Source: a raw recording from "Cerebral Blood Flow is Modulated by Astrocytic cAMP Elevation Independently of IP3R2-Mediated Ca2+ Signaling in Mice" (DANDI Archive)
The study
The authors ask whether a rise in astrocyte cAMP changes the diameter of brain blood vessels, and whether this needs calcium release through IP3R2. Mouse cortical astrocytes express bPAC, a bacterial enzyme that makes cAMP under blue light, delivered by AAV.

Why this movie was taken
It is one of many recordings of bPAC and control mice given blue-light pulses, and was not chosen for what it shows. Male, 12 weeks, ketamine-xylazine anaesthesia; the file lists an Itpr2 (IP3R2 gene) mutant strain, but the caption does not state the IP3R2 genotype. Somatosensory cortex from above, one-photon macroscope. Albumin-mScarlet labels plasma, so surface vessels are bright. Left: fluorescence. Right: smoothed change from the first 18 s (grey none, white +5%, black -5%). Bright lines along both walls mean widening, dark lines narrowing; one of each means movement. Blue light: 18.9 to 19.9 s; dimming of all vessels during the pulse is light leak. Clip 0 to 119.2 s, 150 frames, 0.8 s apart, each averaging 4 raw frames. Sideways shifts were corrected and broad brightness changes divided out; slow, even vessel brightening can come from background bleaching. Scale not recorded.

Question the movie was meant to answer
Does the width of any surface vessel change after the blue-light pulse, and if so which vessels, in which direction, when and for how long?

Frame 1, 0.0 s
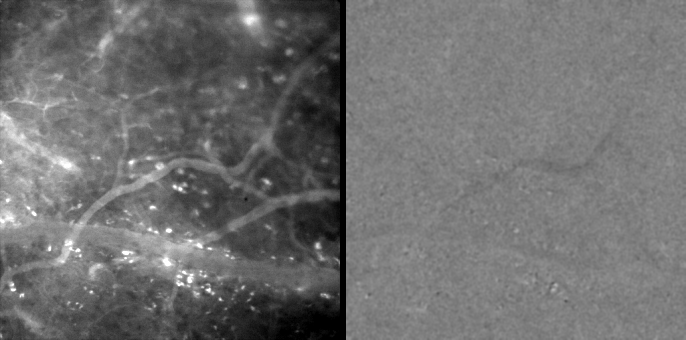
The cortical surface circulation is at rest, before any blue light. Plasma albumin-mScarlet fills the lumens, so each bright edge marks the inner face of a vessel wall. The winding, sharp-edged, branching vessel that passes over the broad, fainter trunk is probably a pial artery, and the trunk probably a vein; arteries commonly cross over veins here, but no marker confirms it. The bright specks clustered along the trunk may be perivascular macrophages holding tracer or autofluorescent material.

In pial arteries generally, rings of smooth muscle set diameter and so blood supply, whereas veins have little contractile muscle and change width less. Astrocytes contact vessels through endfeet and the glia limitans, and can release vasoactive signals. Here bPAC will raise astrocyte cAMP directly, testing whether that alters vascular tone and whether IP3R2-dependent calcium release is required. This animal's IP3R2 genotype is not given, so neither outcome can be predicted.

The vessels sit close to their baseline: the change map is nearly flat, with only a faint dark band along the winding vessel. That band fills the lumen rather than tracing paired walls, and the vessel is within about 1% of its mean resting width, so it more likely reflects a small brightness difference than constriction, though slight spontaneous vasomotion remains possible.

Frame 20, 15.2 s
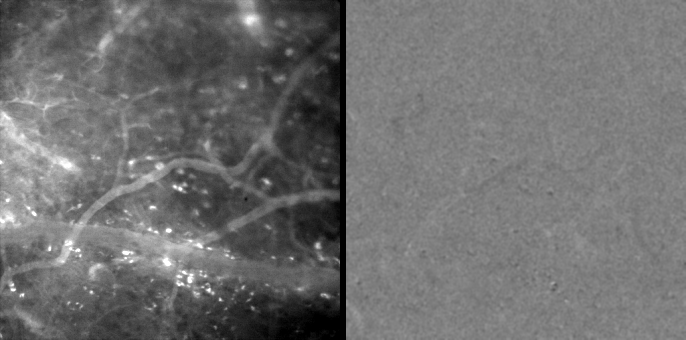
The probable artery shows slight spontaneous vasomotion around its resting calibre. No blue light has arrived, so bPAC has not yet been driven and nothing here can be a response to a light-evoked rise in astrocyte cAMP.

The artery is about 2% wider than its resting mean near 3 s, narrows to about 3% below it at 8.0 s, when thin dark lines follow both walls, and is back by 12.8 s. The segment beyond the vein narrows at the same time, while the vein's tributary stays within about 1% of its own width. A focus shift or breathing movement should have blurred the tributary too, so a brief contraction of arterial smooth muscle is the likelier reading.

The probable vein brightens along its length around 8 s and fades by about 10 s. Its single band does not show paired walls widening, so it gives no evidence of distension.

A response to the pulse must exceed this resting range of roughly 3% either way, or last longer than these few-second swings.

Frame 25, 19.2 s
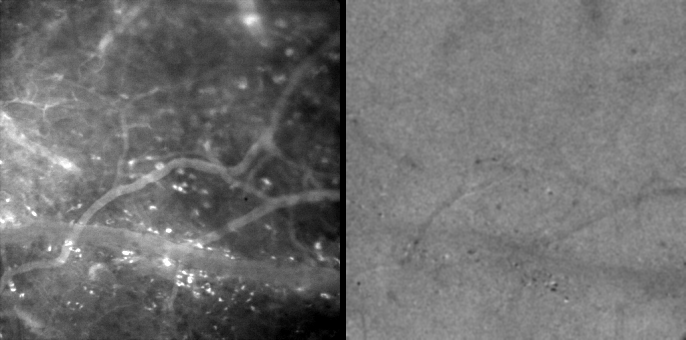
Blue light has just reached the cortex, so bPAC in the astrocytes should now be converting ATP to cAMP faster, but no vessel has left its resting range of calibre. The probable artery and its thin side branch brighten at 16.0 s with thin bright lines along the artery's walls, a widening of about 3% that largely subsides by 17.6 s. The artery begins to widen slightly again by 18.4 s, most clearly in the segment beyond the vein. Both swings start before the light, so smooth muscle vasomotion explains them without cAMP.

At 19.2 s the probable vein, its joining tributary and other vessels darken together across their whole lumens. That is the expected light leak, which lowers vessel contrast, and not constriction. The artery's walls stay faintly bright on parts of its rising limb, and its width is still about 3% above the resting mean, much as at 16.0 s.

Only about 0.3 s of light has passed. In cultured neurons, cAMP-gated currents driven by bPAC peak about 1.2 s after a brief flash (PMC8522238), and astrocyte signalling and smooth muscle relaxation or contraction would add to that delay, so any real response should appear after the light goes off.

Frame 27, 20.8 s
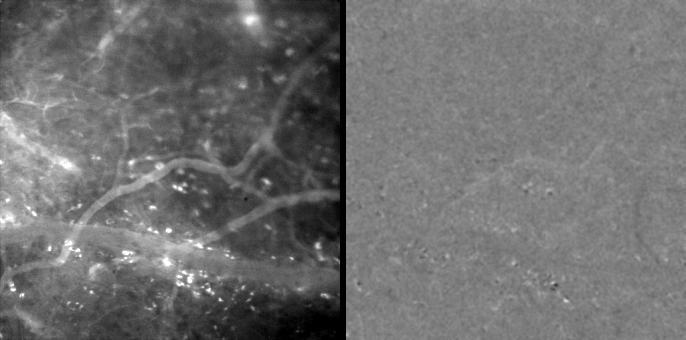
The vessels have not left their resting range in the first second after the light, although the astrocytes have now received the whole pulse. cAMP made by bPAC is probably still rising, since in oocytes bPAC's activity decays in the dark with a time constant of about 10 s (PMC8522238). The whole-lumen dimming of the probable vein and its tributary is about halved at 20.0 s, an averaged frame that still catches the end of the pulse, and nearly gone by 20.8 s. That is too quick for a constriction to form and relax, and supports light leak.

The probable artery carries faint bright lines along its rising limb, its arched middle stretch and the bend beyond, at both 20.0 and 20.8 s. It is about 2 to 3% wider than its resting mean, no more than at 16.0 s, and this swing had begun by 18.4 s, before the light. It is therefore better read as continuing vasomotion than as the first sign of a cAMP-driven dilation. A thin vessel descending toward the vein darkens slightly at 20.8 s, much as it did at 14.4 s before the light, so this is no evidence of a narrowing caused by cAMP. Paired bright lines that strengthen along the artery's walls would favour dilation.

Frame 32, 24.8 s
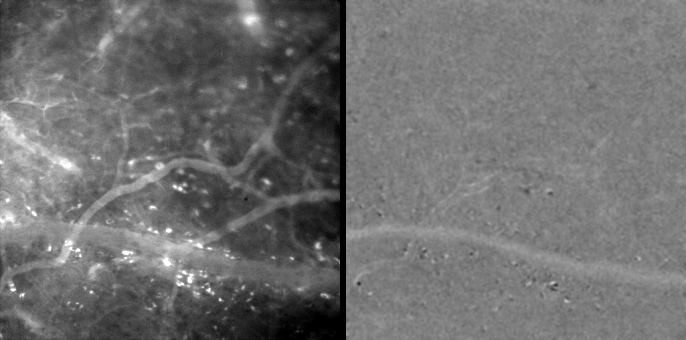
The probable artery now dilates beyond its resting range, the first pattern that fits a response. It first falls slightly below its resting width at 21.6 to 22.4 s, which ends the earlier vasomotion swing. Bright lines then border both walls of its rising limb from 23.2 s, about 3.3 s after the light ended. It reaches about 6% above resting width at 24.0 s and is still about 4% wider at 24.8 s, although the lines look softer. The segment beyond the vein widens too, by about 5 to 6%, and the bend by about 2 to 3%.

Arterial smooth muscle is probably relaxing after astrocyte cAMP rose, perhaps through a signal released at endfeet. Two other causes remain open: a further swing of spontaneous vasomotion, and a direct effect of blue light, which alone can relax smooth muscle and dilate arterioles in mice without any light-sensitive protein (PMC5290324). The timing alone cannot identify the pathway or any role for IP3R2.

The probable vein brightens progressively from 23.2 s across its lumen, without clear paired wall lines. Its tributary brightens only faintly at 22.4 s and keeps its width within 1%, so a general focus shift is unlikely to have widened the artery. More plasma tracer in the vein's lumen or slight distension could explain its band.

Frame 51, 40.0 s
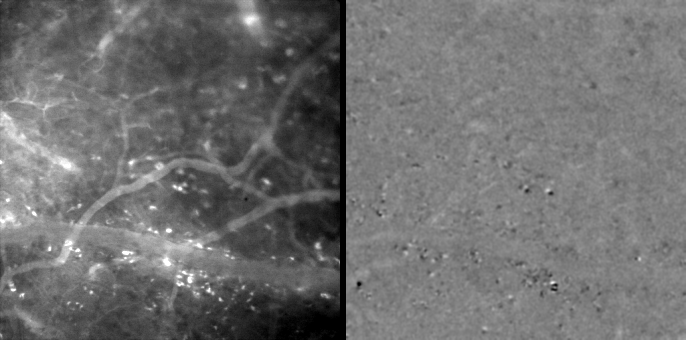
The probable artery stays dilated for about 13 s and then returns abruptly to its resting calibre. From 23.2 to 36.0 s its rising limb averages about 4% above resting width, rippling between about 2% and 6%. The bend and the segment beyond the vein follow the same course, so the arterial tree relaxes as a unit. Paired lines spread over the arch and bend at 26.4 to 27.2 s, blur at the shallowest point near 29.6 s and sharpen again to a second peak at 35.2 to 36.0 s. By 37.6 s the artery is slightly below its resting width, and it is near baseline at 40.0 s, 20 s after the light.

Because the width never falls back to baseline between the peaks, this is one held dilation with vasomotion riding on it, and it clearly outlasts the pre-pulse swings. Smooth muscle probably keeps a lower tone while astrocyte cAMP is raised, then contracts again; nothing here reports cAMP itself, and a direct light effect is not excluded.

The vein's tributary keeps its width within about 1%, which argues against a focus shift behind the artery's change. The vein's band fades by 29.6 s and returns near 32.8 and again near 38.4 s. This reversibility argues against lasting distension; changing plasma content or breathing-related movement is likelier.

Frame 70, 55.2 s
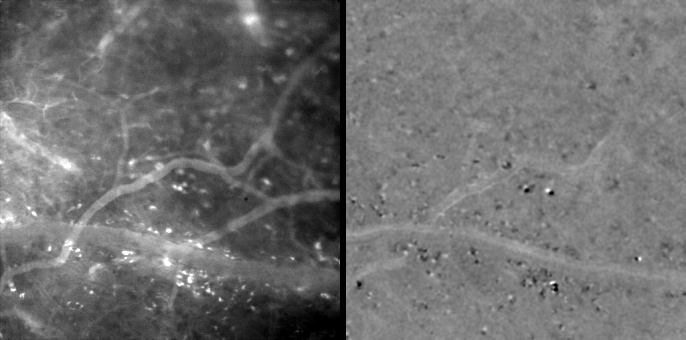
The probable artery dilates again, to the widest it has been, then relaxes and begins to widen once more. It rises from near its resting calibre at 42.4 s to about 8% above it at 44.0 s, with sharp paired lines along the rising limb, arch and bend and in the segment beyond the vein. It holds above 4% until 46.4 s and is back at baseline by 48.0 s. A smaller widening follows at 49.6 s, about 3% on the rising limb and 4 to 5% on the arch and bend, and another is building at 54.4 to 55.2 s, reaching about 4%.

The main peaks at 35.2 and 44.0 s lie about 9 s apart, close to the slow vasomotion band, near 0.1 Hz, analysed in mouse pial arterioles (PMC12096159), but the smaller widenings between them make the spacing uneven. Smooth muscle tone is probably oscillating with a larger swing than before the light; whether astrocyte cAMP still strengthens it more than 20 s after the pulse remains unclear.

The probable vein brightens strongly at 42.4 s, fades, and brightens again several times to 55.2 s, mostly as one band within its lumen, so distension is not shown. Artery and vein are bright together at 55.2 s but not at 44.0 to 44.8 s, so neither alternation nor a common rhythm holds.

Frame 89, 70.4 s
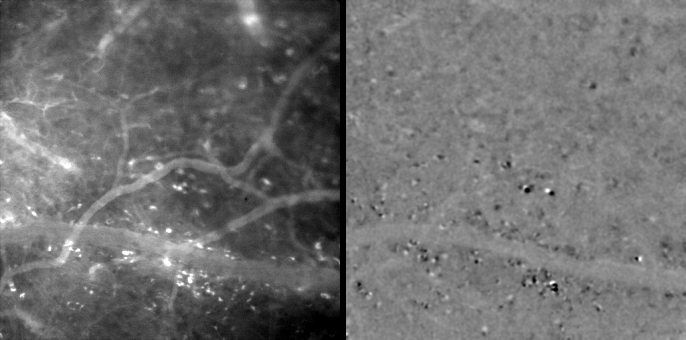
The probable artery completes two more, smaller widenings and then settles near its resting calibre about 43 s after the light. The widening under way at 55.2 s peaks at 56.0 s, at about 5% on the rising limb and 6% on the arch and bend, with lines still tracing the walls. It shrinks to about 1% by 59.2 s, returns to nearly 4% at 60.8 s, and is back at baseline by 63.2 s. From then to 70.4 s the rising limb stays within its resting range, with only faint, unpaired traces; the bend still reaches 3 to 4% at moments, so its return is less complete.

These peaks are lower than the one at 44.0 s, so smooth muscle tone is probably steadying, perhaps because vasomotion waned or any astrocyte cAMP effect faded; the movie cannot separate these. Their spacing of about 5 s is shorter than before, so no single rhythm fits.

The probable vein keeps fluctuating while the artery is quiet. Its lumen brightens at 60.0 to 60.8 s, at 65.6 s and again at 69.6 s, weakening between, without distinct paired wall lines. This gives no good evidence of distension, and arterial widening is unlikely to be driving it. Shifting plasma content or small movements remain likelier, while a pale band persisting between peaks could include slow background bleaching.

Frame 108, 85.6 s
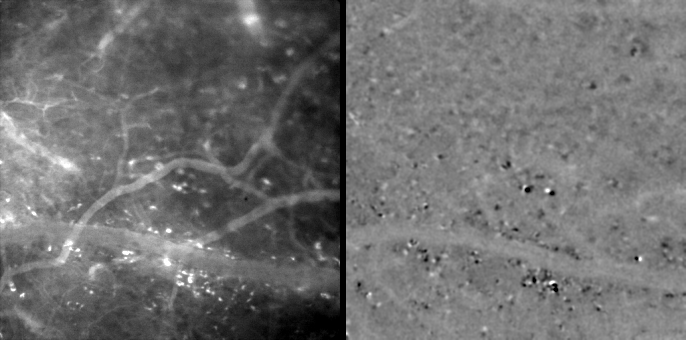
The probable artery narrows slightly and then makes one brief widening about a minute after the light. From 71.2 to 74.4 s its rising limb and the segment beyond the vein lie about 2 to 3% below resting width, no more than the spontaneous narrowing at 8 s. At 79.2 s thin lines edge the rising limb, arch and bend and the artery is about 3 to 5% wider than at rest, then it is mostly back by 80.8 s and slightly below its resting width at 84.8 s. This peak only just exceeds the pre-pulse swings and lasts about 2 s, so smooth muscle vasomotion is a sufficient explanation and a late cAMP-driven dilation is not supported.

A thin vessel descending toward the vein brightens around 76.8 to 80.0 s.

The probable vein brightens across its lumen near 73 and 84 s and weakens between, again without clear paired wall lines. Its tributary, which had brightened only briefly at 22.4 and around 62 s, becomes slowly and more lastingly brighter from about 75 s without widening by more than about 1%. Slow bleaching of the background, a small displacement or a focus change therefore explains it better than distension.

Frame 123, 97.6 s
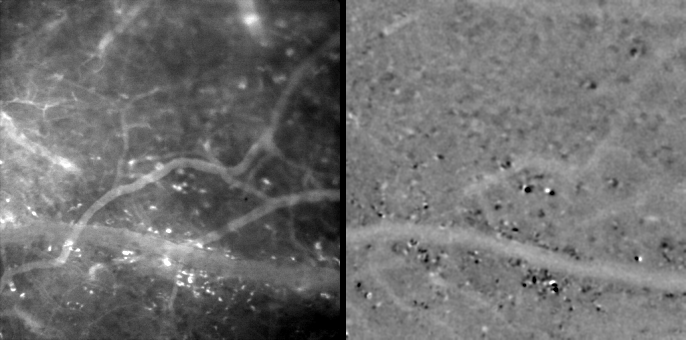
The probable artery shows no convincing widening more than 75 s after the light, only another brief fluctuation. It is quiet from 89.6 to 91.2 s, then thin dark lines edge its rising limb and the bend beyond at 93.6 s. Similar lines appeared near 8 s, before any light, so a slight spontaneous constriction or small displacement needs no cAMP signal to explain it. By 96.0 s these lines are gone and its upper rising limb, arch and bend brighten as a diffuse band, already softer at 97.6 s. Smooth muscle could be relaxing slightly after that constriction, but without sharp paired wall lines the band does not establish dilation.

The probable vein brightens from 96.0 s, first more along one wall, then across its lumen at 97.6 s, while its tributary stays faint. More plasma tracer in the lumen or a focus change could brighten both vessels; the one-sided start suggests slight movement. The rapid rise is too fast for background bleaching, and distension remains unproven.

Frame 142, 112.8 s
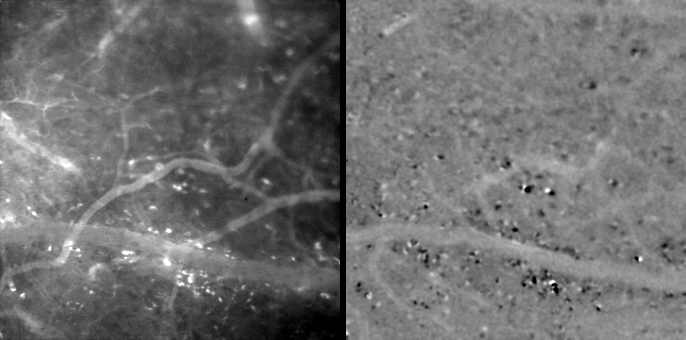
The probable artery makes one small, brief widening and otherwise stays at its resting calibre, more than 80 s after the light. At 104.0 to 105.6 s it is about 3% wider along the rising limb and bend, and 4 to 5% along the arch, where brightening across the lumen also contributes. It is back by 107.2 s and lies 1 to 2% below its resting width from 109.6 to 111.2 s. The signal is a soft band with faint edges rather than the sharp paired wall lines of 35.2 and 44.0 s, and it barely exceeds the pre-pulse swings, so vasomotion is a sufficient explanation.

The probable vein fluctuates on its own schedule. It weakens with the artery by 100.0 s, but peaks at 106.4 s, after the artery's widest point at 104.8 s, and by 112.8 s the artery's arch is bright while the vein is only moderate. A single shared cause, such as blood pressure or focus, therefore does not explain both. The vein's signal strengthens along one wall at 112.8 s, which favours slight movement over distension.

A thin vessel curving away below the vein shows a faint line, clearest at 100.0 s when the larger vessels are dim, so the vessels do not fluctuate together. Nothing here supports a sustained, late cAMP-driven change in calibre.

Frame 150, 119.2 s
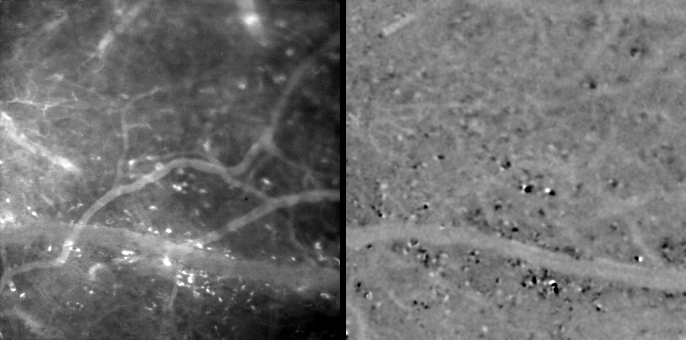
The probable artery ends the recording close to its resting calibre, about 99 s after the light. A last small swing takes it about 2 to 3% wider at 114.4 s, within its pre-pulse range, and it finishes about 2% below its resting width. Its soft band along the arch and bend fades by 116.8 s, returns faintly near 118 s and is weaker at 119.2 s, never forming sharp paired wall lines.

The probable vein dims slightly around 115 to 116 s and then brightens again while the artery is faint. Its tributary and the thin vessel descending toward it also brighten weakly at 119.2 s, perhaps through plasma content or focus. The vein's persistent band could include slow background bleaching and does not show distension.

Over the whole clip, the clearest response is the artery's dilation from 23.2 to 36.0 s, followed by shorter widenings near 44, 56 and 61 s. Smooth muscle relaxing after astrocyte cAMP rose could produce this, with vasomotion superimposed, but this one trial cannot separate that from vasomotion alone or a direct effect of light, and unknown genotype leaves IP3R2's role untested.

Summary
Pial arteries set local blood supply through smooth muscle tone, and astrocytes can influence that tone through endfeet and the glia limitans. Here bPAC should have raised astrocyte cAMP during and for some seconds after the pulse at 18.9 to 19.9 s, although cAMP was not measured. Before the pulse, the probable artery showed spontaneous vasomotion of about 3% either way, including a brief narrowing at 8 s. Vessels dimmed together at 19.2 s from light leak and recovered by 20.8 s. From 23.2 s the artery dilated and stayed about 4% wider until 36.0 s, with peaks near 6%, then returned to its resting width by 37.6 s. Shorter widenings followed, about 8% at 44.0 s, 5% at 56.0 s and 4% at 60.8 s. From about 63 s it stayed near resting calibre, with small swings to 119.2 s. The probable vein brightened and faded repeatedly from 23.2 s, mostly across its lumen, and ended brighter than baseline. This probably reflects plasma content, focus, movement or background bleaching more than distension.

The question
Yes: the probable artery widens. Its rising limb, the bend and the segment beyond the vein change together, beginning about 3.3 s after the light ends. The dilation is held at about 2 to 6% for some 13 s (23.2 to 36.0 s), and shorter widenings at 43.2 to 46.4 s, around 56 s and at 60.8 to 61.6 s follow, with returns to near baseline between the larger ones. By about 63 s the rising limb is back, and later swings hardly exceed the pre-pulse range. I saw no lasting constriction. The vein's tributary keeps its width within about 1%, which argues against a focus artefact, and the vein shows no convincing width change. The artery's response exceeds its vasomotion before the pulse, but one trial cannot prove that cAMP caused it. In companion recordings, probable arteries of this mouse and of two other bPAC mice widened by about 3 to 4% within 10 to 15 s of the pulse, while the main vessels of one control mouse did not widen. That favours a bPAC effect over a direct action of blue light, which can dilate arterioles in mice without light-sensitive proteins (PMC5290324), but control vessel types are unmarked. IP3R2's role stays untested because the genotype is unknown.

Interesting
The artery's dilation carries a ripple, and its later widenings are separate pulses 5 to 9 s apart that shrink and stop after about a minute. Astrocyte cAMP might both lower arterial tone and enlarge vasomotion. My confidence is low, because there are few cycles and a short baseline. Diameter spectra from longer baselines and repeated pulses in bPAC and control mice would test it.

The probable vein fluctuates strongly while its tributary brightens mostly as a slow drift, so local plasma content, flow or depth may differ between them. I am fairly sure of the difference but unsure of its cause. Two-photon line scans of diameter and red-cell speed, with breathing recorded, would separate these.

Some bright specks near the vein gain adjoining dark and bright signals that grow steadily from about 20 s to the end. They shift in different directions while nearby vessels move far less, so uniform tissue drift does not explain them. They could be perivascular macrophages moving or changing their contents, with no sign that the light started it; local distortion or bleaching could add to it. A macrophage label such as CD206, imaged in three dimensions with and without light, would decide.

